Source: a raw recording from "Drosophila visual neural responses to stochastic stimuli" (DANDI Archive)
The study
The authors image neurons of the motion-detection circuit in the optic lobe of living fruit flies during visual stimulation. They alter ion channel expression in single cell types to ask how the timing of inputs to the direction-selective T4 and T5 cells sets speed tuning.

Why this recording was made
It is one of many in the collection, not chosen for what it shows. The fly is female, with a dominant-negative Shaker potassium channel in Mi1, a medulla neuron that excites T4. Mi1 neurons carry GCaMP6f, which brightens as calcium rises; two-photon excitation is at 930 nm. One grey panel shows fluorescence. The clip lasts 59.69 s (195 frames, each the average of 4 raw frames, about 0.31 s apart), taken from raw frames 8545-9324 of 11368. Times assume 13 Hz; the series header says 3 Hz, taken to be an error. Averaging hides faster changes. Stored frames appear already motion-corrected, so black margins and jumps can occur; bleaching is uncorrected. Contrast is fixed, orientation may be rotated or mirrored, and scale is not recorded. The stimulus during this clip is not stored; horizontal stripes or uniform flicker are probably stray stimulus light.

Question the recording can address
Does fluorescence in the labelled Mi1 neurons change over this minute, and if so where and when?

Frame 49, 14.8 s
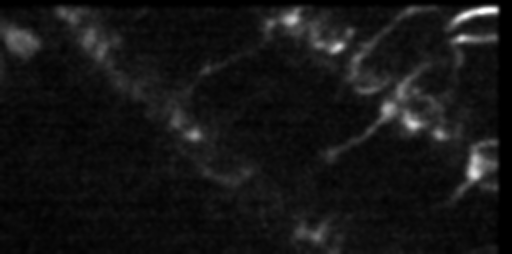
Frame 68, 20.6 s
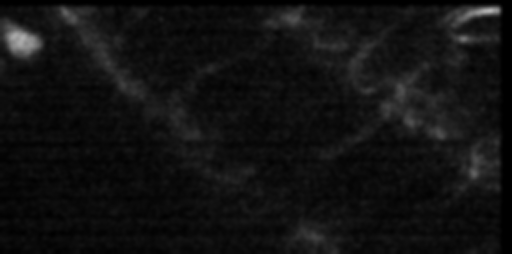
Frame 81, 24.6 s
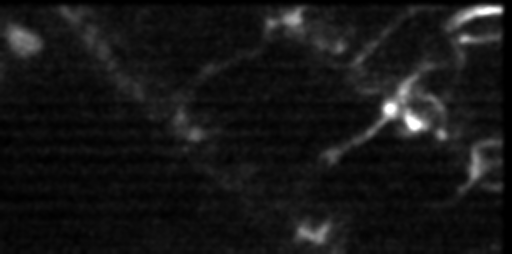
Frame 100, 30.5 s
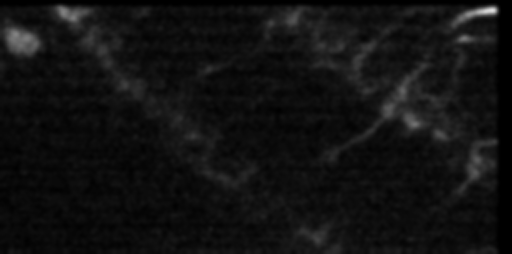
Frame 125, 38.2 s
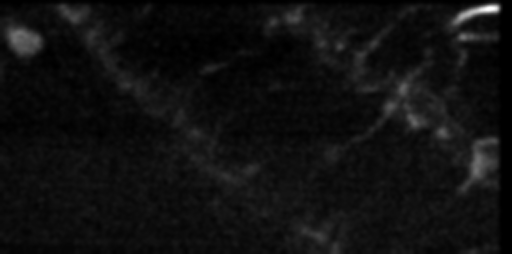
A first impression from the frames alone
Mi1 calcium falls when steady light returns, then often climbs again before the steady period ends. Seen: steady light starts near 0.3, 10.5, 20.6, 30.5, 40.3 and 50.5 s, and the ring falls each time. In most of these periods signal is rising again before or about when fluctuation resumes (4.9, 14.8, 24.6, 44.9 and 55.1-55.7 s). The cells involved vary: the lower outline at 14.8-15.1 s, the ring at 24.6 s, the ring plus upper distal arbor at 44.9 s. The 30.5-35 s period is the exception and stays darkest (32.3, 33.8 s). Inference: a steady-light step may cause an undershoot, from adaptation, lateral inhibition or a slow potassium current, and recovery over seconds would let spontaneous or pattern-driven events return. Entrainment to the roughly 10 s cycle is a more speculative option. Nothing in the background predicts a seconds-long recovery in a cell usually described by sub-second filters.

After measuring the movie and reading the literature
Some fly visual neurons rebound during steady light
In one fly recording, two of six groups of Mi1 structures brightened again in all six steady-light periods after an early low point, but two groups did not, and a second recording with the same fly's label went the other way, so the cause and the generality are unknown.

What counts against this finding comes first. It is not repeated in any of three other movies whose stimulus timing can be read; the only control fly has no readable timing; and a circular-shift test in the main movie gives p = 0.26. The cause is therefore untested.

Mi1 neurons relay brightness increments to the motion detector T4. In this minute from a fly with a dominant-negative Shaker channel, stray screen light reveals 5 s of fluctuating light alternating with 5 s of steady light. The first reader said that calcium falls when steady light returns and climbs again before it ends.

On a strict 10 s schedule, the column containing the ring falls at 5 of 5 onsets and rises within steady light in 6 of 6 periods (1.16-3.01-fold, p = 0.009). The column containing the upper distal arbor and deep bead falls at 4 of 5 and rises in 6 of 6 (1.10-2.29-fold, p = 0.003). The trunk and lower outline rise in 5 of 6 (p = 0.007 and 0.10). Low hook (3/6), deep band (1/6) and cell body (1/6) do not follow. After correction for seven structures the p values are 0.06, 0.02 and 0.05 for the first two columns and the trunk. The result survives two other window choices and is absent in the fluctuating half (3/6 and 2/6). Of 25 automatic regions, 8 rise in all periods and none falls in all.

Averaging four raw frames cannot produce a rise over seconds, and the late window closes before flicker resumes. Residual in-plane shifts are at most 1.7 px. Small focus changes cannot be excluded: similarity to the mean image grows late in every period, as brighter signal would also cause. Six periods from a much longer recording may not be typical.

The rise is not stereotyped: the bead passes threshold between 1.8 and 4.9 s, and shapes correlate at 0.48 at best. In a recording with the same subject id, 18 of 28 regions fall in all three usable periods; a GluCl-RNAi fly is mixed; a second Shaker fly is flat but barely responds. I favour irregular, column-specific activity resuming after the drive ends (about 45%, inferred) over slow recovery from after-inhibition or adaptation (about 30%). An undershoot cannot be shown without a resting baseline.

The source paper was not available and the record does not mention this. The nearest opened paper, PMC13211874, shows Mi1 responses to 5 s flashes without a late rise in the passages read. A Mi1 contrast-adaptation paper could not be opened, so absence from print is weakly tested. Onset-aligned averages over full recordings with the stored stimulus, including control flies, would decide.

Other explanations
1. Slow recovery from after-inhibition or adaptation (about 30%). For: A and B 6/6, random-window p 0.009 and 0.003, not seen in the fluctuating half. Against: deep band 1/6, low hook 3/6 although low hook falls 5/5; 0 of 3 other movies; B rises at 40 s without a preceding fall (0.71). The Shaker-current version is untested.
2. Unrecorded change in the displayed pattern late in the steady period (about 10%). For: stimulus not stored, and stray light cannot show spatial pattern. Against: stripes and mean background stay constant (0.96-1.07), rises start at different times.
3. Entrainment (about 3%): not testable without omitted or lengthened periods.
4. Movement or focus (about 6%). Against: residual shift at most 1.7 px, structures in the same frame that do not brighten. For: similarity to the mean image rises late in every period (0.73 to 0.80, 0.74 to 0.80, 0.74 to 0.82, 0.72 to 0.74, 0.75 to 0.80, 0.76 to 0.79). Brighter signal explains this, but a small z-shift cannot be excluded.
5. Chance (about 6%): circular-shift p = 0.26; A is 0.06 after correction.

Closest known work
Nearest opened: PMC13211874 (passages), GCaMP6f in Mi1 during 5 s ON / 5 s OFF full-field flashes: transient, sustained plateau, return to baseline at offset; silencing C2 gives a larger peak that decays slowly. Same: cell type, indicator, 5 s epochs. Differs: flashes rather than flicker-to-steady, no Shaker block, no late rise in the passages read. Left as new, if real: a column-specific late rise during steady light.
PMC8967382 (opened, passages): L1, main Mi1 input, has transient contrast and sustained luminance components; cites Matulis et al. 2020 for near-instantaneous, strong Mi1 contrast adaptation. No Mi1 rebound in the passages read.
PMC11450186 (opened, passages): luminance gain control in Tm neurons; not about Mi1 rebound.
PMC7003801 (Matulis et al. 2020; not available): probably the most relevant unread paper.
PMC9474608 (source; not available).

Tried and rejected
Stray light and bleaching: background ratio 0.96-1.07, up in 3/6; bleaching would lower, not raise, the signal. Drift: small. Onset boundary error in checks: repeated on a strict schedule; per-period values changed and the 6/6 counts held, while automatic ROIs up in all periods went from 12 to 8 of 25. Averaging: each frame averages 4 raw frames (0.31 s), and the late window ends 4.6 s after onset, before flicker resumes near 5.2 s, so averaging and smoothing cannot create a rise over seconds; they do hide sub-second events, which could make separate events look like a ramp. Excerpt: the clip holds 6 periods of a recording about 15 times longer, so a chance run of rising periods cannot be excluded. Single plane: out-of-plane movement is not measurable. other6 and other2: fits near r = -0.3 and no stripe peak, phases discarded. other5: 3.01 ratio came from a movement dip and was removed. other3: flat but nearly unresponsive (0.99). Soma rises in 6/6 fluctuating halves, so it is not a completely inert reference, though it falls in 5/6 steady periods.

